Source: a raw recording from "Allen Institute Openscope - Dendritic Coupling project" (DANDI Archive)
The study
The authors image GCaMP6f in layer 2/3 or layer 5 pyramidal neurons of awake, head-fixed mice, at two depths of visual cortex at once, to ask whether coupling between apical dendrites and cell bodies depends on how well visual input matches predictions. Mice were habituated to Gabor-patch sequences and natural movies, whose patterns were violated in later sessions.

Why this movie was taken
It is one excerpt of many recordings, not chosen for its content, and may be uneventful. Male mouse 661749 (Cux2-CreERT2;Camk2a-tTA;Ai93, 101 days old), anteromedial visual area, layer 2/3 neurons; brightening reports calcium rises with activity. Left: nominal 60 µm, aimed at apical dendrites (may include upper somata). Right: nominal 175 µm, aimed at cell bodies. Bright cells can ghost at the same spot in the other panel. Gabor sequences ('fixed' block: four 0.3 s images, then 0.3 s blank, every 1.5 s) run throughout; pattern-violating sequences at 7.8–13.5, 25.8–30.0 and 45.3–50.1 s. Mean running speed is 36 then 24 cm/s over 25–30 s, 1 over 45–47.5 s, 43 over 47.5–50 s, otherwise 0. 160 frames over 50.12 s, each averaging three raw frames (9.5 Hz); motion-corrected and denoised by the authors; contrast fixed separately per panel, gamma 0.7. Scale not recorded; orientation may be rotated or mirrored.

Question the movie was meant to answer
Does activity in each plane change with regular sequences, pattern violations or running, and how are the two planes related?

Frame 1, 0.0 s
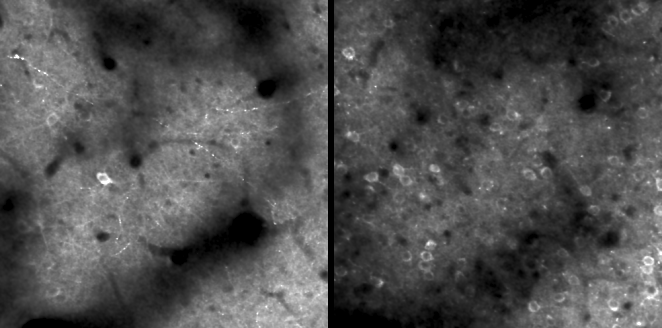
Pyramidal neurons of cortical layer 2/3 gather input on two compartments. Basal and perisomatic synapses lie near the cell body, while apical tufts reach toward layer 1, where feedback from other areas arrives. Spikes, backpropagating action potentials and local dendritic events all admit calcium, which GCaMP6f reports, so the two planes let us ask whether tuft and soma activity rise together when Gabor sequences are regular, violated or accompanied by running.

In the deeper plane, cell bodies appear as rings because the indicator fills the cytoplasm and is largely excluded from the nucleus. The shallower plane is mostly a felt of fine neurites too dense to separate, crossed by a few bright, beaded processes. Their varicosities suggest axons as much as dendrites, so I would not assume they are tufts. One bright soma there is probably an upper layer 2/3 neuron. Blood vessels, which lack indicator, interrupt both planes, and the larger ones shadow the tissue around them.

The mouse is still and the sequence is regular. Most somata are only modestly brighter than the neuropil, with a few standing out, consistent with sparse activity. However, one frame cannot separate calcium from differences in expression or resting fluorescence, so this is only a starting reference.

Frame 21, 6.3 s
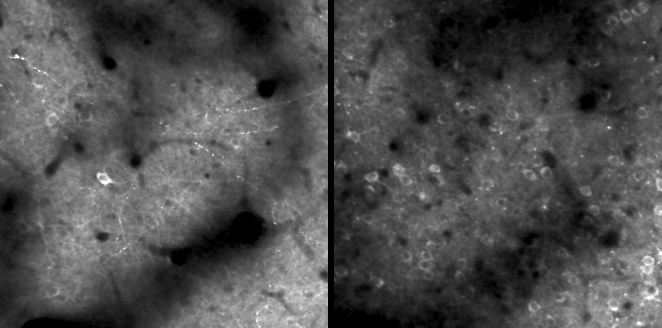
Individual pyramidal neurons fire in brief, unsynchronised bouts while the familiar sequence repeats and the mouse stays still. The bright upper soma goes through a strong calcium rise from 1.9 s that peaks at 2.2 s, probably a short burst of spikes, and by 3.2 s it is nearly back to its starting level. Fluorescence fills the whole cell at the peak, but the display is saturated there, so this need not mean calcium entered the nucleus. Its persistent brightness afterwards suggests high resting fluorescence or expression.

Two deep somata that stood out at the start are caught during transients: one is already falling, the other is still brightening at 0.3 s, and both are almost at rest by 0.9 s. The opening frame was therefore not wholly a resting reference. Their quick decline suits GCaMP6f clearing as calcium is pumped out.

Most other somata change little. The neuropil is not flat: it rises by about 3% in both planes together, peaking near 4.7 s, and sinks again by 6.3 s. No such rise accompanies the upper cell's event, so one cell's burst and the shared neuropil signal are separate things here, and one event cannot tie either to a particular Gabor image.

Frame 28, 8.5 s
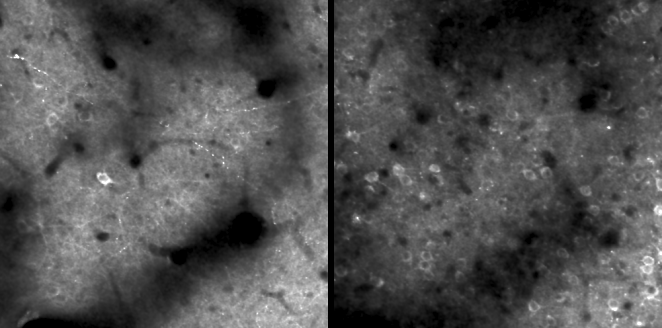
Activity stays cell-specific as the first pattern-violating sequence begins at 7.8 s, but several deep elements brighten in the same moment 0.7 s later. In the deeper plane, one soma in the small cluster at the edge of the field is brighter at 6.6–6.9 s and fades again. A compact source flares at 7.6 s and is nearly gone by 8.2 s. Both begin before the violation. At 8.5 s at least four scattered deep sources rise together, including an edge soma and a compact element below a group of resting somata that could be the cap of a soma or a dendrite cut in cross-section. In a related experiment the violating image is the fourth of the sequence (PMC10860604), which here would begin near 8.7 s, so these rises start before it or only just with it; a shared response to an earlier image, or chance, fits as well.

The neuropil climbs about 2–3% in both planes between 6.3 and 8.5 s. Because the climb began before the violation, onset of the violating sequence did not start it.

In the shallower plane, several beaded processes dim after 6.3 s while the far end of one diagonal string brightens. Opposite changes in neighbouring strings favour calcium activity over expression or focus, though whether they are axons or dendrites stays open. The bright upper soma is steady, and no clear tuft–soma pairing is visible.

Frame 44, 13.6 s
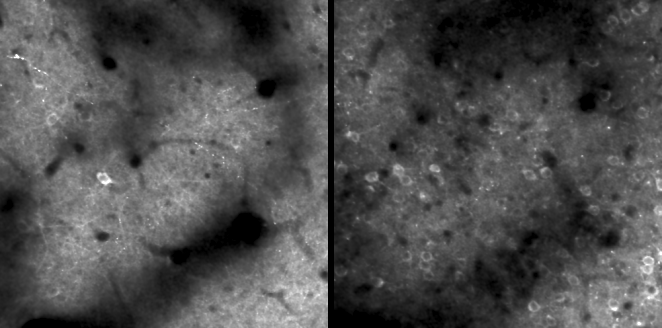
The violating sequences continue almost to the end of this interval, and layer 2/3 shows two kinds of activity: scattered bursts in single cells, and a slow rise shared by the neuropil of both planes. The deep sources that brightened together at 8.5 s peak at 8.8 s and most are back near their earlier level by 9.1–9.5 s, as expected for short spike bursts. Another deep edge soma flares around 10.1 s and is near rest by 11.0 s. A soma beside a large vessel brightens modestly around 9.5–10.1 s and then fades. The compact source beneath the resting somata stays slightly raised, flares again at 10.7 s and is almost at rest by 12 s, so it was active repeatedly.

The neuropil climbs to about 3% above its usual level at 10.7 s, when several shallow processes also flare, then drops within about half a second and is about 1% below by 13.6 s. Neuropil reflects the pooled activity of many axons and dendrites and is known to vary coherently over hundreds of micrometres (PMC5519560), so this is a candidate population signal. It falls while violations continue, so it does not simply follow them.

The beaded processes dim further, while the upper soma stays steady. The scattered events could be spontaneous or image-driven; without repeated trials I cannot attribute them to the violation.

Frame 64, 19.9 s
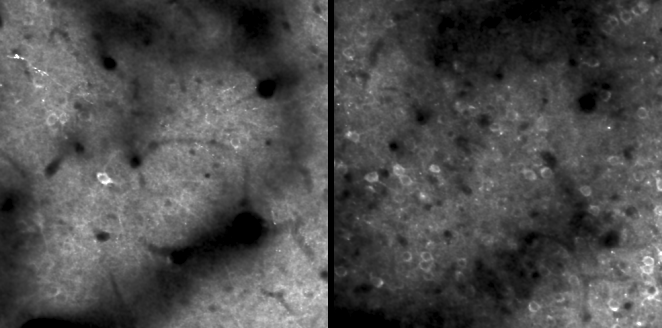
When the violating sequence ends at 13.5 s, layer 2/3 gives one brief shared neuropil rise and then settles to a low level, with the mouse still and the regular pattern back. The neuropil of both planes dips by 14.5 s, rises about 3–4% by 15.8 s and then sinks to its lowest stretch so far, about 3% below usual, from 17.7 s. The soma beside the large vessel that fired during the violation fires again at 15.1–15.8 s with the same strength, so its activity does not depend on violating images. A deep soma near the edge, with one side already bright, flares at 17.7 s and is back near its earlier level by 18.9 s, consistent with a brief spike burst. Nearby somata stay steady, so this is not shared drive across the group.

In the shallower plane, a compact process below the brightest beaded one has two separate calcium events, at 16.1–16.4 s and 17.7–18.0 s, and is back to rest by about 19.5 s. The second coincides with the deep soma's flare, but the first has no such partner and the two lie far apart, so nothing shows they belong to one cell.

Fine beads fade through this interval while the surrounding texture keeps its sharpness, so falling calcium in these neurites fits better than a focal shift.

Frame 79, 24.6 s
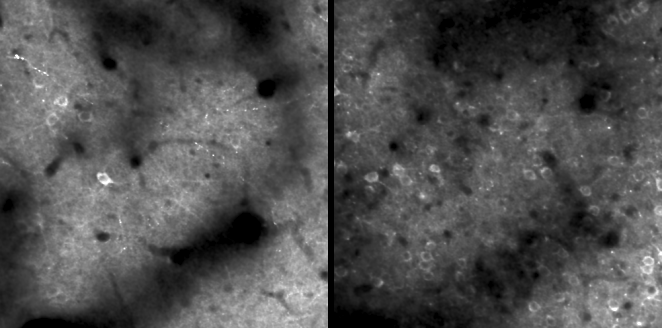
The neuropil of both planes starts a shared climb at about 23.3 s, before any reported running and while the pattern is still regular. Until then activity is sparse and the neuropil low. A deep edge soma flares at 20.8 s and is near rest by 21.4 s, consistent with a short spike burst. At 22.1 s several elongated shallow processes beside the vessel-shadowed tissue light together, then disappear by 23.0 s. They may be dendritic branches sharing an event, but nothing beneath them brightens and no source soma can be traced. At 23.6 s the deep soma that was firing when the movie opened fires again, and a branched shallow structure brightens alone at 24.0 s.

By 24.6 s the neuropil has gained about 3–4% in each plane, one upper soma has become a bright ring, and separate beaded strings brighten elsewhere. Their regular varicosities favour local pyramidal axons, so spikes arriving in several axons could explain this better than tuft activity. A rise across both depths, in somata, strings and neuropil, is what growing arousal before a running bout might produce, but with no pupil record here that is a guess, and blood-volume or motion changes could add to the neuropil signal.

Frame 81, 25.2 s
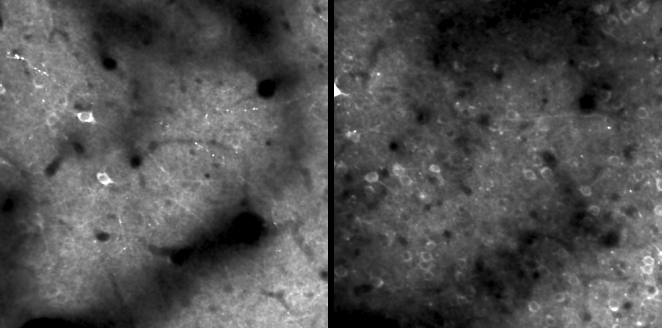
Layer 2/3 cells now fire in quick succession around the reported start of running, each on its own schedule, while the neuropil of both planes completes a shared rise. The neuropil reaches about 2.5% above its usual level at 24.9–25.2 s, roughly 5–6% above its low point less than two seconds earlier. The upper soma that was bright at 24.6 s has dimmed by 24.9 s and is only faint by 25.2 s. A close neighbour, still a dim ring at 24.9 s, then flares, lighting its cytoplasm and the base of a process while its nucleus stays darker. That is probably a spike burst; the handover between neighbours does not show that one drives the other.

A deep soma at the field edge begins to brighten at 24.6 s, is strongly lit by 24.9 s and stays bright. The new edge signal in the shallow plane sits at the same spot and is far weaker until the deep cell saturates the display, so I read it as a ghost, not a second cell. A long, thin deep neurite, faintly visible before, strengthens gradually, perhaps a dendrite or axon.

All this precedes the violation at 25.8 s, and the neuropil rise began before the reported running, so arousal leading into movement is a plausible but unproven cause.

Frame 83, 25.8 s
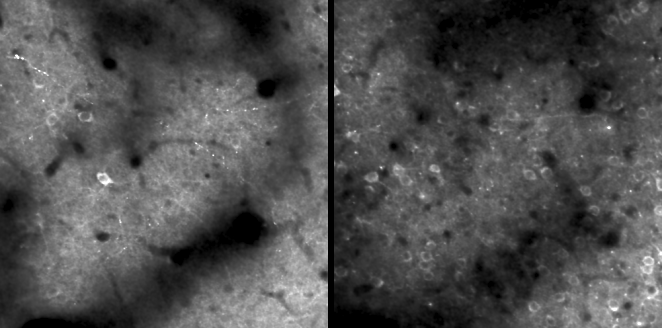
Two active layer 2/3 somata, one in each plane, fall back toward rest just as the next violating sequence begins, and the shared neuropil rise ends with them. The upper soma that flared by 25.2 s is still bright at 25.5 s, then shrinks to a modest ring by 25.8 s. Its burst has probably stopped, and calcium is being pumped and buffered away; display saturation may hide when the decline began. The deep edge soma fades over the same 0.3 s, and its counterpart in the shallow plane goes with it, which strengthens the ghost reading.

The neuropil drops by about 2% in both planes between 25.2 and 25.8 s, so the rise around running onset was transient and did not last through the reported running.

From the stimulus timing, these declines fall in the blank before the violation, so they are not a response to it. Loss of visual drive could explain them, but one trial cannot show that.

Meanwhile, a compact deep source and one shallow beaded string brighten slightly, and the long deep neurite remains visible. The persistently bright upper soma barely changes.

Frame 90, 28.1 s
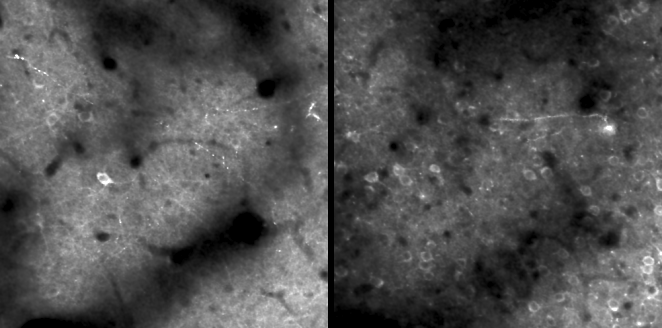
A deep compact structure and a long, smooth neurite become strongly active together at 28.1 s, just as a branched process flares near the edge of the shallow plane. Because the neurite runs into the compact source, and both brightened weakly around 26.5 s, I now read them as parts of one cell: probably a dendritic trunk cut across, with a side branch. The small shallow spot directly over that source follows the deep signal and is probably a ghost. A second faint shallow spot, part of the way from there to the branch, lights with the branch. It has no deep match of its own, so it could be a stretch of an oblique dendrite linking the two. This is the first plausible tuft–deep pairing, though still laterally offset; neither the branch nor the second spot flared with the weaker deep event.

Elsewhere, a deep edge soma fires at 26.2–26.5 s and clears by 27.1 s; a source beside a vessel flares at 26.2 s and again around 27.4 s. The bright upper soma peaks near 27.1 s. Local flares are now frequent, and the neuropil of both planes rises about 2% to a peak near 26.5–26.8 s before falling back by 27.7 s. All this follows violation onset during reported running, so neither cause can be separated.

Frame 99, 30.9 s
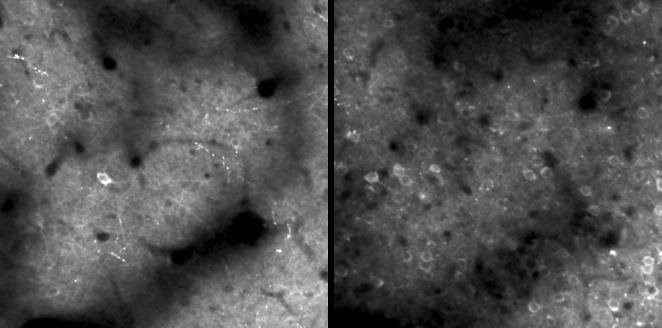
One shallow–deep pair ends its calcium event and a second pair begins. The first pair's compact deep source and shallow branch peak together at 28.4 s, just after the neurite; by 29.0 s the branch is nearly gone and the neurite faint. This shared time course strengthens the case for linked activity, but one coincidence between offset structures cannot show they are one cell. The neurite clears faster than the compact source, which shrinks to a small point by about 29.9 s, as expected if thin processes, with more membrane per volume, extrude calcium sooner.

A deep point then lights by 29.0 s and stays bright past 29.9 s, while a shallow process a short way to one side brightens over the same period, peaking at 29.3–29.6 s. Their courses match closely, so this is another candidate for a deep trunk and the tuft branch above it; a faint shallow spot right over the deep point is probably a ghost. At 30.9 s a third process flares beside the vessel-shadowed tissue, together with a spot seen at nearly the same place in both planes.

The neuropil of both planes peaks about 2% above usual at 29.0 s and is back by 29.9 s, as running and the violation end around 30 s.

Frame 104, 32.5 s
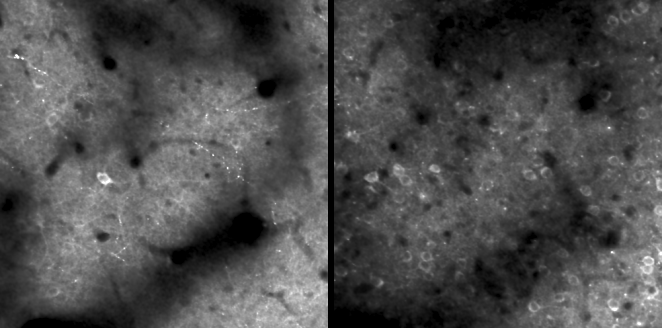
A shallow process, a spot beside it and a deep compact source go through one calcium event together during the first regular sequence after the violation, with the mouse still. The shallow signals peak at 31.2 s, fall sharply by 31.5 s and are nearly at rest by 32.2 s. The deep source begins to rise slightly earlier, at 30.6 s, and decays a little more slowly.

The spot is unlikely to be only a ghost. It is nearly as bright in one plane as in the other, whereas other strong flares leave about a tenth or less in the opposite plane; its centre is also slightly displaced between depths. Both planes therefore probably cut the same dendritic trunk as it climbs toward layer 1, and the process beside it, which has no deep match, could be its tuft branch. A calcium event spanning both depths fits a spike burst backpropagating from below, given the earlier deep rise, but frames 0.3 s apart cannot establish direction.

Elsewhere, beads along one shallow string strengthen from 31.8 s while another string dims, probably different axons. The neuropil of both planes falls about 3–4% from 31.8 to 32.5 s, without any change of running or pattern then.

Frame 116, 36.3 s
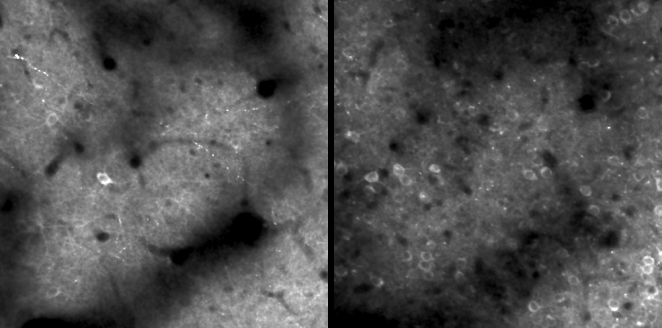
Layer 2/3 stays sparse while the regular sequence runs and the mouse stands still, with one clear somatic event. In the touching pair of deep somata near the field edge, one cell brightens from 34.0 s, fills its ring at 34.4 s, and is back near rest by 35.0 s. That fits a short spike burst, after which calcium is extruded and buffered. Its partner barely changes, so neither touching somata nor a shared local environment makes them fire together. No process in the shallow plane flares with it, but its tuft may lie outside the field or be too thin to stand out.

In the shallower plane, the beaded string that strengthened earlier dims over about two seconds, and a short process cluster near a vessel also fades. Another string stays bright and sharp, which favours falling calcium in particular neurites over a focal shift.

The neuropil of both planes is at a low point at 32.8 s, about 3–4% below usual, and recovers within a second to hold near its usual level. This recovery comes with no change in pattern or movement, so slow shared fluctuations arise under constant conditions.

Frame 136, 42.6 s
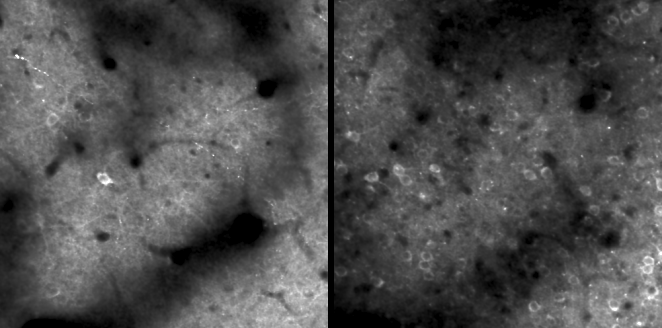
Layer 2/3 enters its quietest stretch so far: the mouse stands still, the regular sequence repeats about four times, and no burst lights a whole soma in view. Local flares fall well below their rate during the preceding violation and running. The neuropil of both planes stays near or slightly above its usual level until 39.4 s, then sinks by about 4% to a low at 42.6 s. The lull therefore includes a decline shared across both depths while stimulus and movement stay constant, perhaps a drop in arousal.

The remaining deep activity is in small elements. One compact source flares at 37.5 s. The deep point that was paired with a shallow process at 29 s brightens weakly at 37.5–38.1 s, without a clear response above it. At one edge, a process beside the touching soma pair is brightest at 40.0 s and back by 40.7 s, while both somata stay steady, so it probably belongs to another cell. At the opposite edge, the cut-off soma that fired near 25 s brightens at 40.3 s and is at rest by 41.0 s. A compact point lights at 42.6 s, perhaps a neurite in cross-section.

In the shallower plane, beads along the central strings fade gradually while the brightest string and the upper soma persist, so declining firing in some axons is likely.

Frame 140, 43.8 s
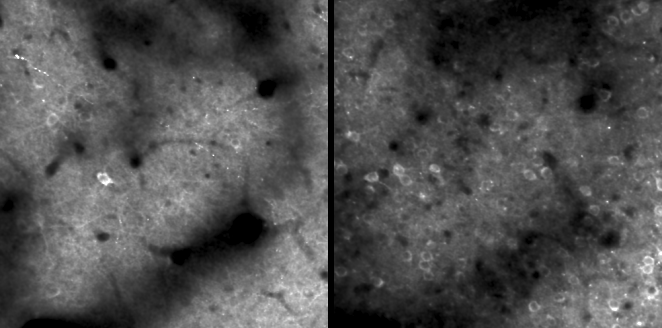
The quiet lull ends with a fast shared rise: between 42.9 and 43.8 s the neuropil of both planes climbs by about 4–5%, the steepest change so far, while the mouse is still and the sequence is regular. Many fine axons and dendrites becoming active together could do this; a haemodynamic or small motion contribution cannot be excluded, though fine texture stays equally sharp. Neither running nor a violation can be its cause, so a spontaneous change of cortical state is a reasonable guess.

Single elements do not follow it. The compact deep source that lit at 42.6 s holds its brightness until 42.9 s, drops by 43.2 s and leaves only a faint residue by 43.8 s, just as the neuropil rises. The fast fall fits extrusion from a small compartment, probably a neurite cut in cross-section, though whether dendrite or axon remains open. At 43.8 s another tiny deep point brightens beside the vessel-shadowed tissue, too new to interpret.

In the shallower plane, some central beads weaken slightly, while the upper soma and the brightest string persist. No shallow process follows the deep event, so local activity here occurs without visible coupling even though the background signal moves in step across planes.

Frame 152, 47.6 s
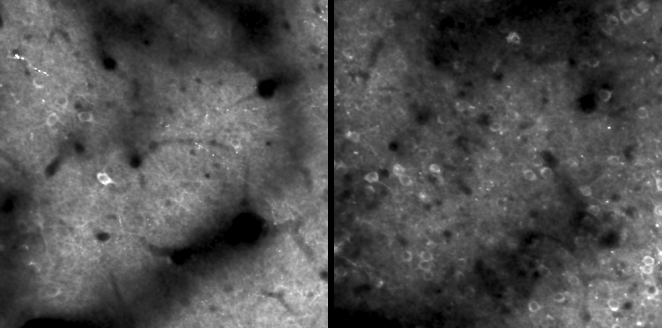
Individual layer 2/3 cells fire one after another across the start of the last violation. The deep soma beside the large vessel is already brightening at 44.4–45.1 s, before the violation at 45.3 s, jumps to a peak at 46.0 s and has lost about four fifths of its rise by 47.0 s. A slow climb followed by a jump suggests scattered spikes and then a burst. A neighbouring soma beside the same vessel fired both in the first violation and two seconds after it, so activity here is not specific to violations, and this rise began too early to be caused by one. At 46.0 s a compact point and a small soma or its cap, both further along the plane, brighten in the same frame; the latter flares again at 47.0–47.3 s and is nearly gone by 47.6 s. By then a soma in the dark, vessel-shadowed tissue has lit, with a faint process nearby that may be its dendrite, and an upper soma has become a slightly clearer ring.

The neuropil of both planes is high at 44.1 s, dips at 46.3 s and peaks again about 3% above usual at 47.3 s. Its first peak precedes the violation and its second precedes most of the reported running, so neither is a simple response. No shallow process clearly pairs with the deep somata.

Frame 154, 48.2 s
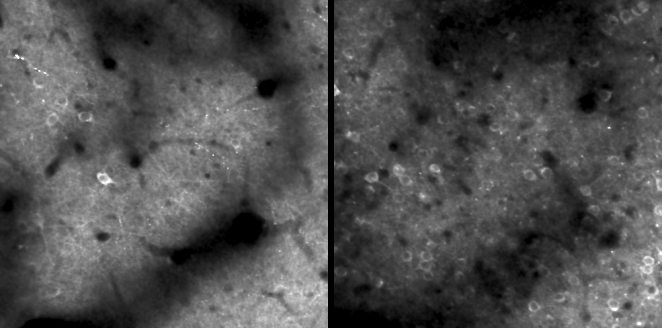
The neuropil of both planes falls as the reported running bout begins, while activity keeps passing from cell to cell. From its peak at 47.3 s it has lost about 3–4% by 48.2 s. This is the reverse of the rise around the first bout, so running does not push the shared signal in one fixed direction here; movement of the brain or of blood volume during running could also contribute.

The soma in the vessel-shadowed tissue, lit at 47.6 s, is weaker by 47.9 s and barely distinguishable by 48.2 s, so its event was probably a short spike burst followed by calcium extrusion. A small bright process near the deep plane's edge fades over the same 0.6 s. By 48.2 s the deep soma cut off by the opposite edge, which also fired near 25 s at the first running bout and again at rest near 40 s, has lit, with no evident shallow match.

In the shallower plane, two neighbouring upper somata become clearer rings while the surrounding neuropil dims, and the persistently bright soma and main beaded string hold steady. Rings brightening against a falling background, with the fine texture no sharper, favour modest calcium rises in these cells over a focal shift.

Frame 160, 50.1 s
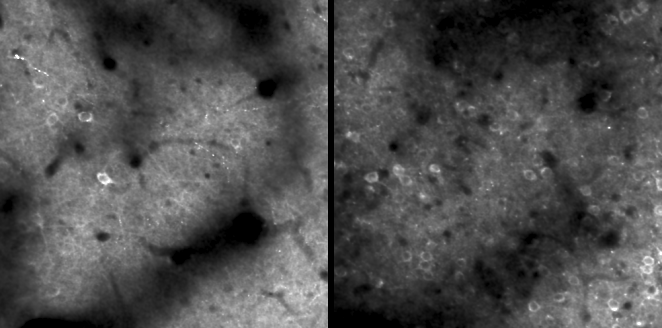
Two neighbouring upper layer 2/3 neurons fire in turn as the last violation and reported running end, and they are the same two that fired, in the same order, around the first running bout at 24.6–25.2 s. The first brightens at 48.5 s and is back near rest by 49.2 s. The second then rises by 49.2 s, peaks around 49.5 s and has lost most of its rise by 50.1 s, while a third neighbour and the persistently bright soma hold steady. The second cell's nucleus stays darker, as expected for cytoplasmic indicator. The deep edge soma fired close to both occasions too. A small group recruited around running is possible, but two occurrences cannot establish it, and the edge soma also fired once at rest.

In the deeper plane, that edge source fades by 48.9 s, and a soma in a corner cluster peaks near 49.2 s, just before the upper cell. They are far apart, so nothing links them.

The neuropil of both planes sinks to about 2.5–4% below usual at 49.5 s, then starts to recover. Across the excerpt it moves in step in the two planes but follows neither regular images nor running consistently, while a few coincident shallow and deep events remain suggestive, but unproven, evidence of coupling.

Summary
Layer 2/3 pyramidal neurons combine local input near the soma with feedback onto apical tufts. Spikes and dendritic events admit calcium, which GCaMP6f reports. Here activity had two layers. Single cells flared in a sparse, staggered way and mostly dimmed within about a second, probably as short spike bursts ended and calcium was extruded or buffered. Examples are an upper soma at 2.2 s and deep somata near 10.1, 17.7 and 34.4 s. Beneath them the neuropil of both planes rose and fell together by up to 6–7% over seconds (correlation about 0.95), with peaks near 10.7, 25, 29, 44 and 47.3 s and lows near 18–23, 32.8, 42.9 and 49.5 s.

The neuropil climbed from 23.3 s, before reported running, and shallow processes and upper somata became livelier. Three shallow–deep coincidences followed: a neurite, its compact deep source and a lateral shallow branch at 28.1–28.4 s; a deep point and a nearby shallow process at 29.0–29.9 s; and a process with a spot present at both depths at 31.2 s. Local activity was quietest around 36–43 s. Single cells then fired in turn through the last violation.

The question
The movie answers this only partly. I found no response locked to each image of the regular sequence in the neuropil. Deep local flares were about twice as frequent during violating as regular sequences (roughly 2.5 against 1.1 per second), and the neuropil averaged just over 1% higher. With only three violations, though, shifting their times along the recording gives differences this large about one time in fourteen and one in twenty. Two violations overlapped running, and three other recordings showed no convincing increase in flares. Running gave no consistent effect: the neuropil rose around the first bout, beginning before it, and fell during the second. In V1 of the same mouse that day it did follow running (correlation about 0.8). Similar fluctuations occurred in a still mouse without violations. The planes share the slow neuropil signal, although haemodynamic or motion contributions are possible, whereas individual flares mostly stay in one plane. Best evidence for coupling is the 31.2 s spot, too bright at both depths to be the usual ghost, then 28.1 s and 29 s; cell identity remains unproven.

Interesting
1. The deep neurite and shallow branch flared together at 28.1 s, whereas the weaker deep event near 26.5 s had no clear shallow match; likewise the deep point paired at 29 s brightened weakly near 37.8 s alone. Calcium may spread between compartments only during strong events. Confidence is low, because they may be different cells and weak branch signals could be missed. Event-by-event amplitudes over the session, plus a z-stack or sparse labelling to trace the arbor, would test this.

2. Some central beaded strings in the shallow plane fade by 19.9 s, are bright again near 30 s and weaker by 42.6 s. Their return argues against simple bleaching, and the tissue's fine texture shows no loss of focus, so slow changes in axonal firing are the better explanation; confidence is moderate. A calcium-independent second fluorophore would confirm it, and reconstruction would identify axons.

3. The same two neighbouring upper somata fired in the same order at 24.6–25.2 s and at 48.5–49.5 s, both near running bouts, with one deep edge soma active close to each. They may share a state-dependent drive yet spike separately, or this may be chance. Confidence in the staggering is good, in a link low. Cross-correlations against shuffled data, then targeted single-cell photostimulation, would test it.

